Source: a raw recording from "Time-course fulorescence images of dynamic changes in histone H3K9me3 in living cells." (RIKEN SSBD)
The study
The dataset concerns Hismet-HP1aCD, a FRET probe for histone H3K9 trimethylation made of full-length histone H3 linked to the HP1-alpha chromodomain, between CFP and YFP.

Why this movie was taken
It is one of five short photobleaching (FRAP) recordings in COS-7 cells (African green monkey kidney line) made to compare the mobility of the probe, CFP-H3, a K9 reporter and the probe's W41A chromodomain mutant. This cell expresses the K9 reporter, inferred from its name to be an earlier FRET reporter built on a short H3 tail peptide. Top panel: CFP fluorescence in grey, showing where the protein is, not a FRET ratio. Bottom: the same 36 x 9 µm strip across one nucleus in a dye-free channel, probably transmitted light. 30 confocal frames, 0.17 s apart, 0 to 4.96 s; 0.047 µm per displayed pixel. Frames 1-10 are before the bleach. A spot a quarter of the way from the left edge, near mid-height, is bleached at the start of frame 11 (1.70 s, about 40 ms); the bright band atop that frame is probably bleach light. Lightly smoothed, fixed contrast, fading uncorrected. Only about 3.3 s follow the bleach.

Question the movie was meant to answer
How mobile is the K9 reporter in the nucleus, judged by CFP fluorescence in and around the bleached spot over time?

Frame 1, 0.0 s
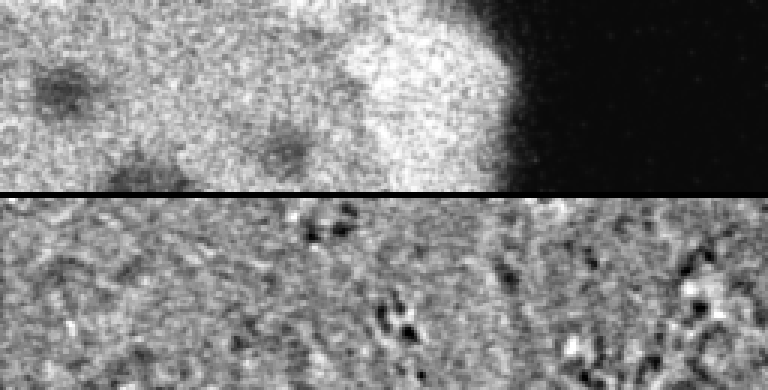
The K9 reporter fills this COS-7 nucleus and is almost absent beyond its edge, where the granular texture of the dye-free panel suggests that cytoplasm continues. This confinement fits nuclear import and retention, though the import signal is not specified. The reporter presumably carries a short H3 tail peptide and a chromodomain between CFP and YFP: methylation of the peptide would let the chromodomain bind it, changing FRET. CFP alone shows only where the protein is, not its methylation.

Before bleaching, the protein is spread through the nucleoplasm without obvious heterochromatin foci. Three dimmer patches are probably nucleoli, which partly exclude it. The brighter zone by the nuclear edge may be a thicker part of the nucleus or a local accumulation; one optical plane cannot decide.

Full-length H3 can be built into nucleosomes and, in other cells, mostly exchanges over minutes to hours. A peptide reporter lacking the histone fold should instead diffuse, perhaps slowed by brief chromodomain contacts with endogenous H3K9me3. Bleaching will test this in fairly uniform nucleoplasm between the dim patches. Free molecules should mix within a fraction of a second to seconds, even blurring the hole during the bleach; chromatin-bound ones should leave a lasting dark spot.

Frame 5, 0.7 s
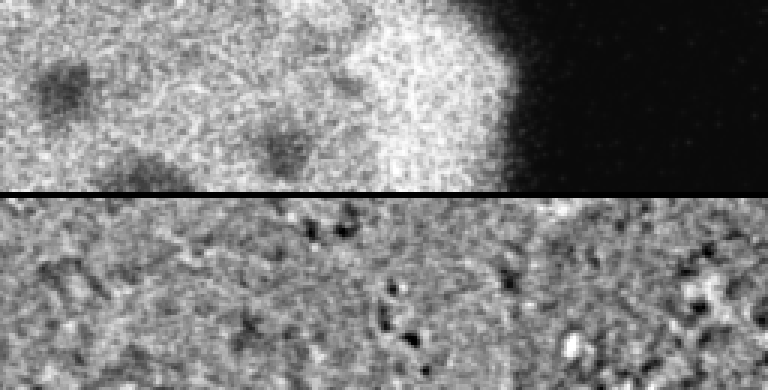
The K9 reporter's distribution does not visibly change over these 0.7 s: it stays confined to the nucleus, with the same three dim patches and the same brighter zone by the edge. The patches persist in place while the fine speckle around them reshuffles from frame to frame, so they are real compartments, as nucleoli would be, and the speckle is mostly photon noise.

A steady pattern does not mean still molecules. Freely diffusing reporter, with equal numbers entering and leaving each region, would look the same as reporter fixed on chromatin; only bleaching can separate them. What this interval does provide is a baseline: the nucleus barely shifts and any fading from imaging is too small to see here, so a dark spot that later forms or fills should reflect bleaching and molecular movement rather than drift of the nucleus.

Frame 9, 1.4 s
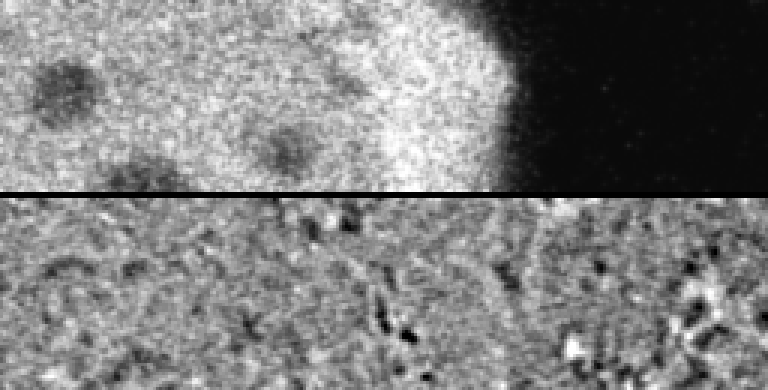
The K9 reporter holds the same steady distribution up to 1.4 s: the nucleolus-like patches stay dim and in place, the nuclear edge does not move, and the bright zone beside it keeps its level to within about 1%. No net redistribution of reporter is under way before the bleach.

A fainter fourth dip beside the bright zone recurs in every frame and is real. Pooling the frames so far shows it as the end of a narrow, curved dim groove that follows the zone's inner border, which suits a fold or indentation of the nuclear envelope better than a small round nucleolus.

In the dye-free panel, a few dark granules lie just inside this border. Most stay put, but one has travelled more than 1 µm along the border since the start, at roughly 1 µm per second. That is a speed expected of a cytoplasmic organelle carried by motors and is unlikely for a body embedded in chromatin, so cytoplasm probably lies over or under the nucleus here. This favours a change in nuclear shape or thickness over local binding of the reporter, but remains a guess.

The region to be bleached still shows no dark spot, so its prebleach level is stable, and mobility remains untested.

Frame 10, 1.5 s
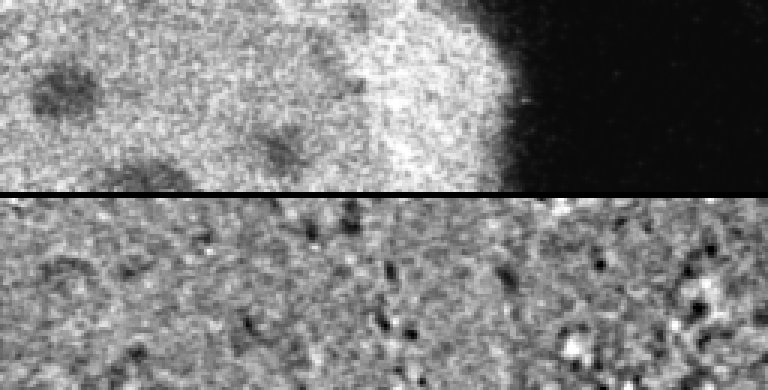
The K9 reporter does not visibly redistribute in this last frame before the bleach, and the zone by the nuclear edge is as bright as in the frames before. The outlines of the nucleolus-like patches look a little ragged and different, but their positions hold, so this is noise at their borders and not nucleolar remodelling.

These patches keep about half the signal of the nucleoplasm, well above the near-black cytoplasm. Either some reporter enters the nucleoli, or light from nucleoplasm above and below them leaks into the optical section; this plane cannot separate the two. If the reporter proves mobile, the patches would reflect a steady partition, with molecules continually passing around or through them.

The nucleoplasm to be bleached is still even, giving a stable reference for judging any later loss and refilling.

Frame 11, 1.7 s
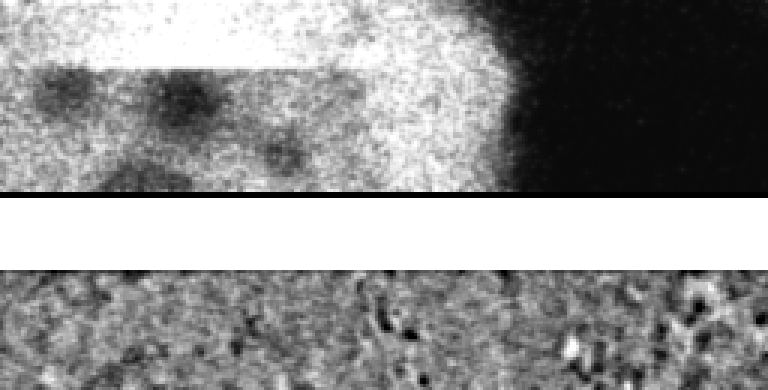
The laser pulse destroys CFP fluorescence in a patch of nucleoplasm between the nucleolus-like regions, without removing the protein. The spot, roughly 3 µm across, was even nucleoplasm at 1.5 s and is now darker than the nucleoli. The neighbouring patches and the nuclear edge hold their places, so this is no shift of the nucleus. Bleach light hides the upper part of the spot.

The hole shades gradually into its surroundings, and the nucleoplasm toward the small patch on the edge side may be slightly dim. Bleached reporter moving out and intact reporter moving in during the pulse would do this, but so would a bleaching beam with soft edges, so blur alone does not prove mobility. Nor does the hole show binding: it was scanned within tens of milliseconds of the pulse, and in other nuclei freely diffusing proteins of this general size need about that long or longer to cross a few micrometres. The next frames should separate rapid refilling from retention on chromatin.

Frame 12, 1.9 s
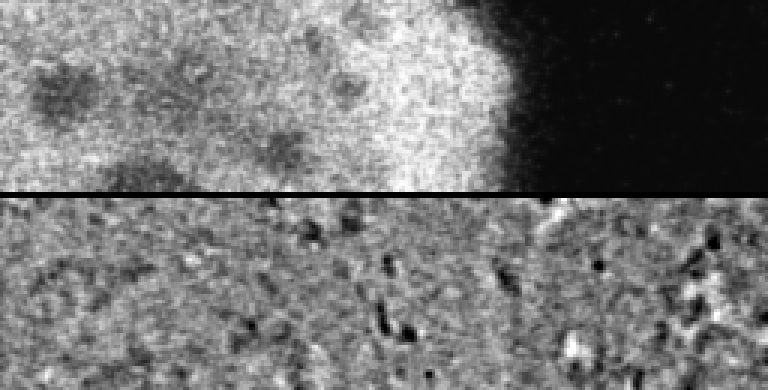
Within 0.17 s, intact K9 reporter has moved in from the surrounding nucleoplasm and replaced about half of the signal lost from the bleached spot, so much of the protein here is mobile. The middle of the hole rises from about a fifth to nearly three fifths of its prebleach level; the hole was darker than the nucleolus-like patches, and those patches are again the darkest places in the nucleus. They and the nuclear edge hold position, so nuclear drift did not fill the hole.

The hole also widens, from about 3 to nearly 5 µm across at half depth, because bleached molecules spread out while bright ones enter. Recovery of CFP from a reversible dark state would not widen it, and in the CFP-H3 recording made the same way the hole neither widens nor refills, so dark-state recovery contributes little.

This spreading corresponds to an effective diffusion of roughly 10 µm² per second, too fast for most of the reporter to be held in nucleosomes. Brief chromodomain contacts remain possible. The dimming that remains may be unfinished mixing or a bound fraction; later frames should help decide.

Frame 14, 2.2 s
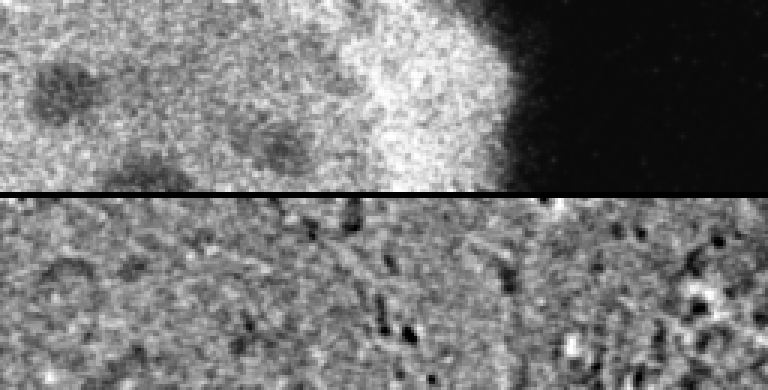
The K9 reporter keeps mixing, and about half a second after the pulse the bleached spot has become a broad, shallow depression. Its middle climbs over these 0.34 s from about three fifths to about four fifths of the prebleach level and is nearly level with the nucleoplasm 1 to 4 µm around it, which is itself 15 to 20% down. The deficit has therefore moved outward: it is now about 7 µm across and fades gradually farther away, leaving only a faint greyness to the eye between the nucleolus-like patches. The slower finish fits diffusion: exchange is fastest while the gradient is steep and slows as bright and bleached molecules even out.

This favours unfinished mixing over a large chromatin-bound fraction as the cause of the earlier residue, because stably bound bleached reporter would have kept a dim spot of the original size in place, as the histone CFP-H3 does when bleached the same way. A small bound fraction, or contacts lasting only fractions of a second, could still escape notice here.

The nucleolus-like patches stay dim beside this refilling nucleoplasm, so mobile reporter still has a lower steady level there; the ragged border of the patch on the edge side is within noise.

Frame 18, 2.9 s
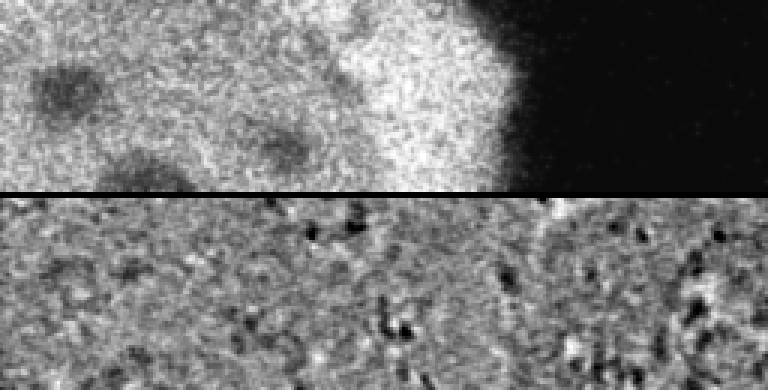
The K9 reporter has nearly finished mixing locally: by about 1.2 s after the pulse, the bleached nucleoplasm matches the unbleached nucleoplasm a few micrometres around it to within the speckle. The faint greyness of 2.2 s thins out over the next few frames and does not return, so it was mostly unfinished mixing. Bleached molecules have not simply vanished but been diluted outward: the spot and the nucleoplasm around it are alike about 10% dimmer than before the pulse, while the distant zone by the nuclear edge has lost only 1 to 2%. Imaging alone would dim both alike. Any bound fraction must be small or exchange within about a second.

Such mobility limits what this probe can report. A molecule that crosses micrometres in about a second probably carries its peptide's methylation away from where it was acquired, so its FRET would tend to average over the nucleus and not mark local chromatin. That is a plausible reason to build a probe on full-length H3.

The nucleolus-like patches stay dim and in place, their ragged borders only flickering.

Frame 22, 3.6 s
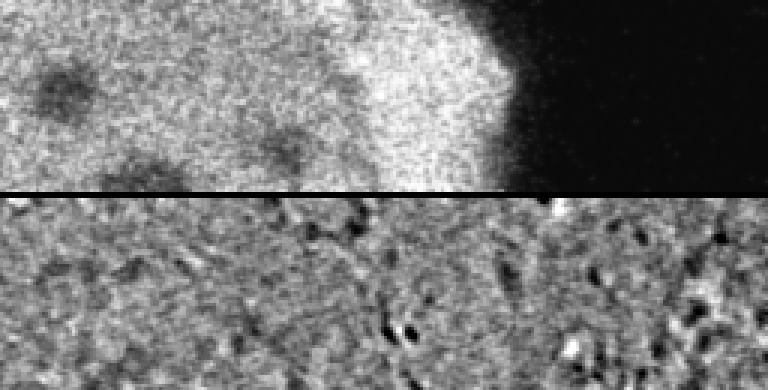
The K9 reporter completes the slow tail of its mixing: from 2.9 to 3.6 s, up to about 1.9 s after the pulse, the bleached nucleoplasm rises only a few percent more, to about nine tenths of its prebleach level, in step with the nucleoplasm around it. This gentle creep is what diffusion leaves once the steep gradient has gone. No dim remnant emerges at the bleach site: spot and surroundings agree to within about 2%, which limits any fraction held on chromatin to a few percent.

The zone by the nuclear edge keeps its brightness, with a fairly sharp inner border. Reporter that evens out across micrometres in about a second should erase a mere excess of free molecules there. The step therefore probably reflects a thicker slice of nucleus in the optical section, or more accessible volume or rapidly exchanging binding sites. The zone lies 10 µm or more from the bleach, so diffusion would bring few bleached molecules there within this time; its own exchange rate is untested and slower binding there also remains possible.

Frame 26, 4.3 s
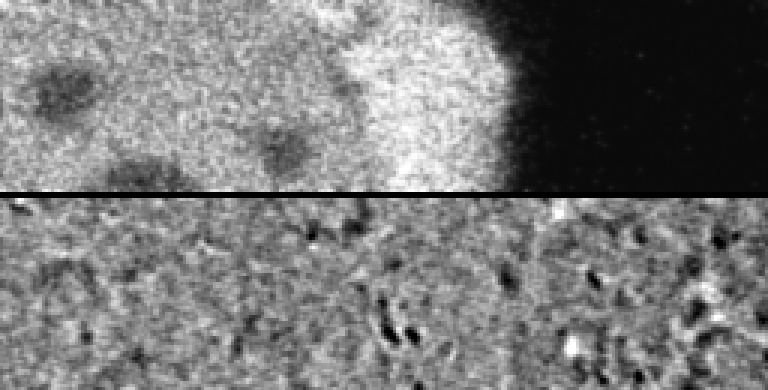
The K9 reporter stays near its plateau through 4.3 s, about 2.6 s after the pulse: the bleached nucleoplasm is level with its surroundings, and differences between frames are within flicker. A slowly releasing bound pool large enough to see would have left a dim spot of the original size, and there is none. This recording is too short to characterise a small pool that exchanges over minutes or longer; core histones exchange slowly in other cells (PMC4053610).

The nucleolus-like patches remain dim long after the reporter beside them has mixed, so their low signal is a maintained partition and not slow filling. It is not a sealed one, though: although none of the patches was the bleach target, their own weak signal has fallen by roughly 6 to 11%, much as the nucleoplasm's has. Bleached molecules have probably entered them in exchange for bright ones, unless the signal comes from nucleoplasm above and below. Free GFP diffuses inside nucleoli in HeLa cells (PMC6053083), so entry is plausible.

In the dye-free panel, pooled frames show a dark arc around the round patch farthest from the nuclear edge and another along the border of the patch cut by the strip's margin. These matching refractive boundaries support dense bodies, and make nucleoli the likely identity of both.

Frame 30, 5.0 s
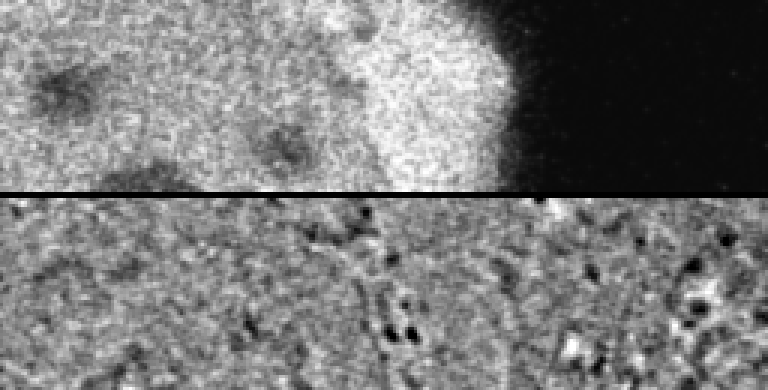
The K9 reporter ends the recording still at its plateau, about 3.3 s after the pulse: the bleached nucleoplasm stays level with its surroundings, and the changing outlines of the nucleolus-like patches are flicker. Most of the reporter therefore moves freely on this timescale, although a bound pool of a few percent is not excluded.

This mobility also bears on its confinement. Molecules that cross micrometres in under a second must constantly reach the nuclear envelope, yet the cytoplasm stays nearly black, so binding to chromatin is probably not what keeps them in. More likely, two fluorescent proteins plus the other domains make a molecule too large to leak quickly through nuclear pores, and import returns any that escape.

In the dye-free panel, a faint line seems to follow the inner border of the bright zone near the granules. If real, it favours a fold or thickness step over local binding there.

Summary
The K9 reporter is concentrated in this COS-7 nucleus, with the cytoplasm nearly black. From 0 to 1.5 s it keeps a steady pattern: broad nucleoplasm, three dimmer patches that are probably nucleoli, and a brighter zone by the nuclear edge. At 1.7 s the laser destroys CFP fluorescence in a patch about 3 µm across without removing the protein. By 1.9 s intact molecules entering from surrounding nucleoplasm have replaced about half the lost signal, while bleached ones spread outward and widen the hole to nearly 5 µm. By 2.2 s the middle is back to about four fifths of its prebleach level in a broad, shallow depression; by 2.9 s it is level with the nucleoplasm around it to within the speckle, and after a last gentle rise it stays near nine tenths to 5.0 s. The missing tenth is largely bleached reporter diluted into this part of the nucleus. The nuclear edge and dim patches stay in place, so drift did not fill the hole.

Such mixing suits a peptide reporter that is not built into nucleosomes. Its chromodomain may still make brief contacts with chromatin. CFP alone does not report methylation, and nuclear import plus slow leakage of a large molecule probably maintain the confinement.

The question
The K9 reporter is highly mobile: most molecules exchange across the bleached nucleoplasm within about half a second. The even nucleoplasm at 1.5 s, the hole at 1.7 s and its half-refilling and widening at 1.9 s show the movement; 2.2 and 2.9 s show mixing finishing, and 3.6 to 5.0 s show no lasting dim spot. The refilling and widening fit an effective diffusion of roughly 10 µm² per second, a rough value because frames 0.17 s apart catch little of the early recovery and the nucleus extends beyond the strip. It resembles the 8 to 15 µm² per second measured for free GFP in fibrillarin-rich parts of HeLa nucleoli (PMC6053083). A bound pool of a few percent, and millisecond contacts, remain possible. The companion recordings sharpen the contrast: the hole in CFP-H3 keeps its size and stays almost dark to 5 s, and that in the full-length-H3 FRET probe refills by only about a tenth or a little more. The peptide reporter is thus far more mobile than either, though this is one cell of each; W41A was not compared here.

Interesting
1. The bright zone by the nuclear edge keeps a sharp inner border throughout, although reporter mixes freely nearby. A narrow, curved dim groove runs along the upper part of that border. The zone could be a thicker or folded part of the nucleus (more likely) or a region of rapid binding (less likely). A z-stack with a lamin marker, a free nuclear CFP control and bleaching inside the zone would separate these.

2. The nucleolus-like patches stay dim beside mobile reporter, yet their own weak signal falls roughly 7 to 10% after the bleach along with the nucleoplasm, suggesting a maintained partition that molecules still cross. Arcs in the dye-free panel outline two of them, which supports nucleoli. A nucleolar marker such as fibrillarin would settle the identity, and bleaching inside one would show whether reporter truly enters or the signal comes from above and below.

3. One dark granule in the dye-free panel travels nearly 2 µm along the bright zone's inner border in the first 2 s, about 1 µm per second, while its neighbours stay put. It is probably a cytoplasmic organelle moving over or under the nucleus on microtubules. One small CFP dip in the groove coincides with a dark granule, but the two largest granules inside the zone have no matching dip, so granules do not generally shadow or indent the nucleus. Three-dimensional imaging with envelope and organelle markers would test this.

